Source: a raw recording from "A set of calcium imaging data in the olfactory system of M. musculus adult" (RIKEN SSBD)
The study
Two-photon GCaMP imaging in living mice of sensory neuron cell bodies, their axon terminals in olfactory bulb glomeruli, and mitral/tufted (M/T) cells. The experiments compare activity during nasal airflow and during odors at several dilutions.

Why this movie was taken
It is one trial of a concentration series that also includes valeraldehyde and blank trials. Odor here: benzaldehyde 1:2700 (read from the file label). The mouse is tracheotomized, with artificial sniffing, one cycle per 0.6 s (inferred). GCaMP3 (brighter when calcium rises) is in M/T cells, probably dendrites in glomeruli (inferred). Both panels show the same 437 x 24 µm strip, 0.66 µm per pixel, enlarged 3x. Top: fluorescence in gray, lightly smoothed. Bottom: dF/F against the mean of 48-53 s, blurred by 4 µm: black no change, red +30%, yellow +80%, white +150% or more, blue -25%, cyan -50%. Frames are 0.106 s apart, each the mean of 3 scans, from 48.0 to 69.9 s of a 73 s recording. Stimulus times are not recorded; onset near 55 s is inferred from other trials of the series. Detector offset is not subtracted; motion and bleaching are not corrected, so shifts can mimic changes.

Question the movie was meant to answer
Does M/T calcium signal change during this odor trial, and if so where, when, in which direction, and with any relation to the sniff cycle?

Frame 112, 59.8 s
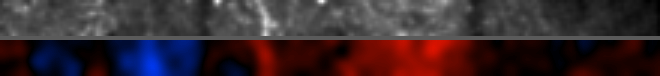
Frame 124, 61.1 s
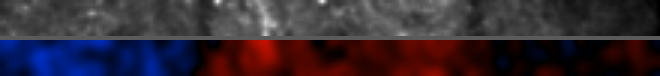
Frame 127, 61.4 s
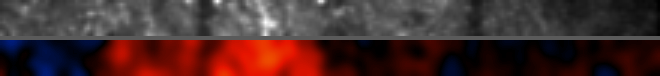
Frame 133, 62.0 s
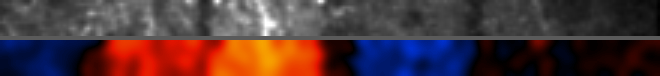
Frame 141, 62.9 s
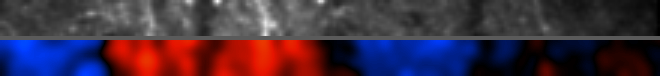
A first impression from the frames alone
One thin process in the far territory shows its own brief offset response while its surroundings do not. Seen: a thin process becomes distinct in the fluorescence panel and forms a narrow raised streak in dF/F at 61.7, 62.0 and 62.4 s, with remnants at 62.9-63.0 s. The neuropil around it is only weakly raised or already at or below rest. Everywhere else responses fill whole domains. The notes treat this territory as one unit. Inference: this may be a dendrite of a different M/T cell passing through, perhaps with a tuft in an offset-excited glomerulus, or one cell with its own offset timing. Lateral dendrites can cross beneath foreign glomeruli (established knowledge).

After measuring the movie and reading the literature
One thin fibre brightens as the smell ends
In the smell centre of one living mouse, a single thin nerve-cell fibre brightens for about a second or longer around the time a smell is thought to end, while the tissue right beside it stays quiet or brightens about a second later; this happened at the same place in three of four odor trials and not in the one no-odor trial.

What cannot be tested comes first. No stimulus record, odor-duration series, z-stack or repeat of any condition is available. 'Offset', cell type and mechanism are therefore inferred, and everything here concerns one process in one mouse.

In the weak benzaldehyde trial, the territory beyond the second gap brightens during the odor and then falls to about rest or below. One oblique process shares that rise (17% against 15-17%), then brightens alone for about a second, peaking at 62.35 s: +21% against +1% and -3% in flanks 7 µm away. Because the ROI was first drawn partly on this response, I redrew it from the two other responding trials. The excess stays at 20%, while earlier blocks of the same length lie between -1.3% and +2.2%. None of 143 other positions on the strip equals it, though one beside a domain edge reaches 15%.

Movement of the measured size gives at most 3%. The display is an average of three scans, which can blur time by 0.1 s but cannot create a line lasting 14 frames. The dF/F rendering is not the source either, since the measurement uses the gray panel. That panel is smoothed and its offset is not subtracted, so percentages are approximate. An axial tilt limited to this spot is not excluded.

The response repeats at the same place in both 1:100 trials (held-out 36% and 35%) and is absent in the blank and in valeraldehyde 1:8100: 3 of 5 movies, 3 of 4 odor trials. The valeraldehyde 1:100 trial includes about 1 px of local movement and counts for less.

In two of the three responding trials the territory away from the line does not pass a +15% criterion. In one, strong benzaldehyde, it does, 1.0-1.5 s after the process. So a lead rests on one trial. Against independence, the trace resembles the branching-process domain in both 1:100 trials (0.92, 0.74) and clearly differs only in the weak one (0.22). Also, the resting bright ridge in the blank lies 2-5 px from the active line, so the visible resting fibre and the active one may not be identical. After strong odor the excess persists for seconds, so 'brief' describes the weak trial only.

The first reader's observation stands; the idea of a different M/T cell is possible but unproven. A sister dendrite, a foreign dendrite or an interneuron process all fit. The nearest paper opened is PMC3578271, which shows OFF calcium responses in juxtaglomerular cell bodies and tests odor duration. What may be new is a single process measured against the glomerular signal around it. The source paper was not available.

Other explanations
A. Lateral or focal motion (about 4%). Against: Bz2700 and Bz100 show no displacement of 0.5 px or more in the window, and shifts of the measured size give 3% at most. For: Va100 has a local shift of 0.75-1.25 px and texture correlation 0.86-0.88, so it is the weakest trial. Simulated lateral shifts do not test axial tilt, which is not excluded without a z-stack.
B. Glow from a strongly driven neighbour (about 2%). Against: in Bz2700 the adjacent domain d4 falls while the process rises, and the streak falls to zero on both sides within about 5 µm.
C. Delayed response to odor onset rather than offset (about 20%). All odor trials apparently have the same duration, so this is untested. Against: the rise falls near the time other domains change.
D. Juxtaglomerular interneuron process (about 20%). For: OFF juxtaglomerular cells are published (PMC3578271). The record only infers M/T cells.
E. Sister M/T dendrite v foreign dendrite (undecided, about 50:50). For sister: shared odor-time rise in Bz2700 and a residual partly following the territory's sniff rhythm in Bz100 (0.43); both could come from neuropil inside the ROI. For foreign: response where the territory stays silent (Va100), although a sister with different inhibition would look alike. No matching tuft or continuation was evident by eye in the strip maps; no correlation map was computed.
F. Chance or circular choice of one streak (about 1%). Against: held-out lines.

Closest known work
Passages, not whole papers, were opened.
Nearest: PMC3578271: juxtaglomerular neurons with transient calcium rises at odor offset, verified with different odor durations. Same: local offset-type calcium rise in the glomerular layer. Differs: cell bodies; duration was tested there and could not be here. Left as possibly new: a single thin process in presumed M/T-labelled tissue, compared directly with the glomerular signal around it.
PMC6397952: a subset of M/T cells signals concentration decrements. Differs: spikes, no dendritic location.
PMC5890244: sister M/T cells respond with diverse timing. Differs: first sniff after onset, spikes.
PMC3610170: diffuse M/T signals attributed to long lateral dendrites. Differs: no single dendrite resolved; apparent offset responses linked to sniff bursts, which artificial sniffing (itself inferred) should prevent here.
PMC6175855: tight neuropil and diverse interneuron on/off times in one glomerulus under light stimulation. Differs: no single process.
PMC8059884: diverse glutamate dynamics on M/T dendrites. PMC4219419: tufted cells with fast on/off kinetics. No single-process offset response in the passages read.

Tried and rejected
Motion and sharpening as the cause: rejected for Bz2700 and Bz100, less firmly for Va100. Circular ROI drawing: held-out lines keep the result; a line from resting brightness in the blank keeps 11-16%. Propagation along the process: not resolved; segments rise with no consistent order across trials, and the top is strongest only in the two 1:100 trials. Sniff rhythm of the excess: 0.026 v 0.014 at baseline in Bz2700 over about two sniffs, uninformative; 0.086 in Bz100, possibly from flank mixing. Exact match with d3: rejected in Bz2700 only; similar in Bz100 and Va100. First attempt at the held-out test returned no output and was rerun. One literature search on mitral-cell rebound was refused because the limit was reached.

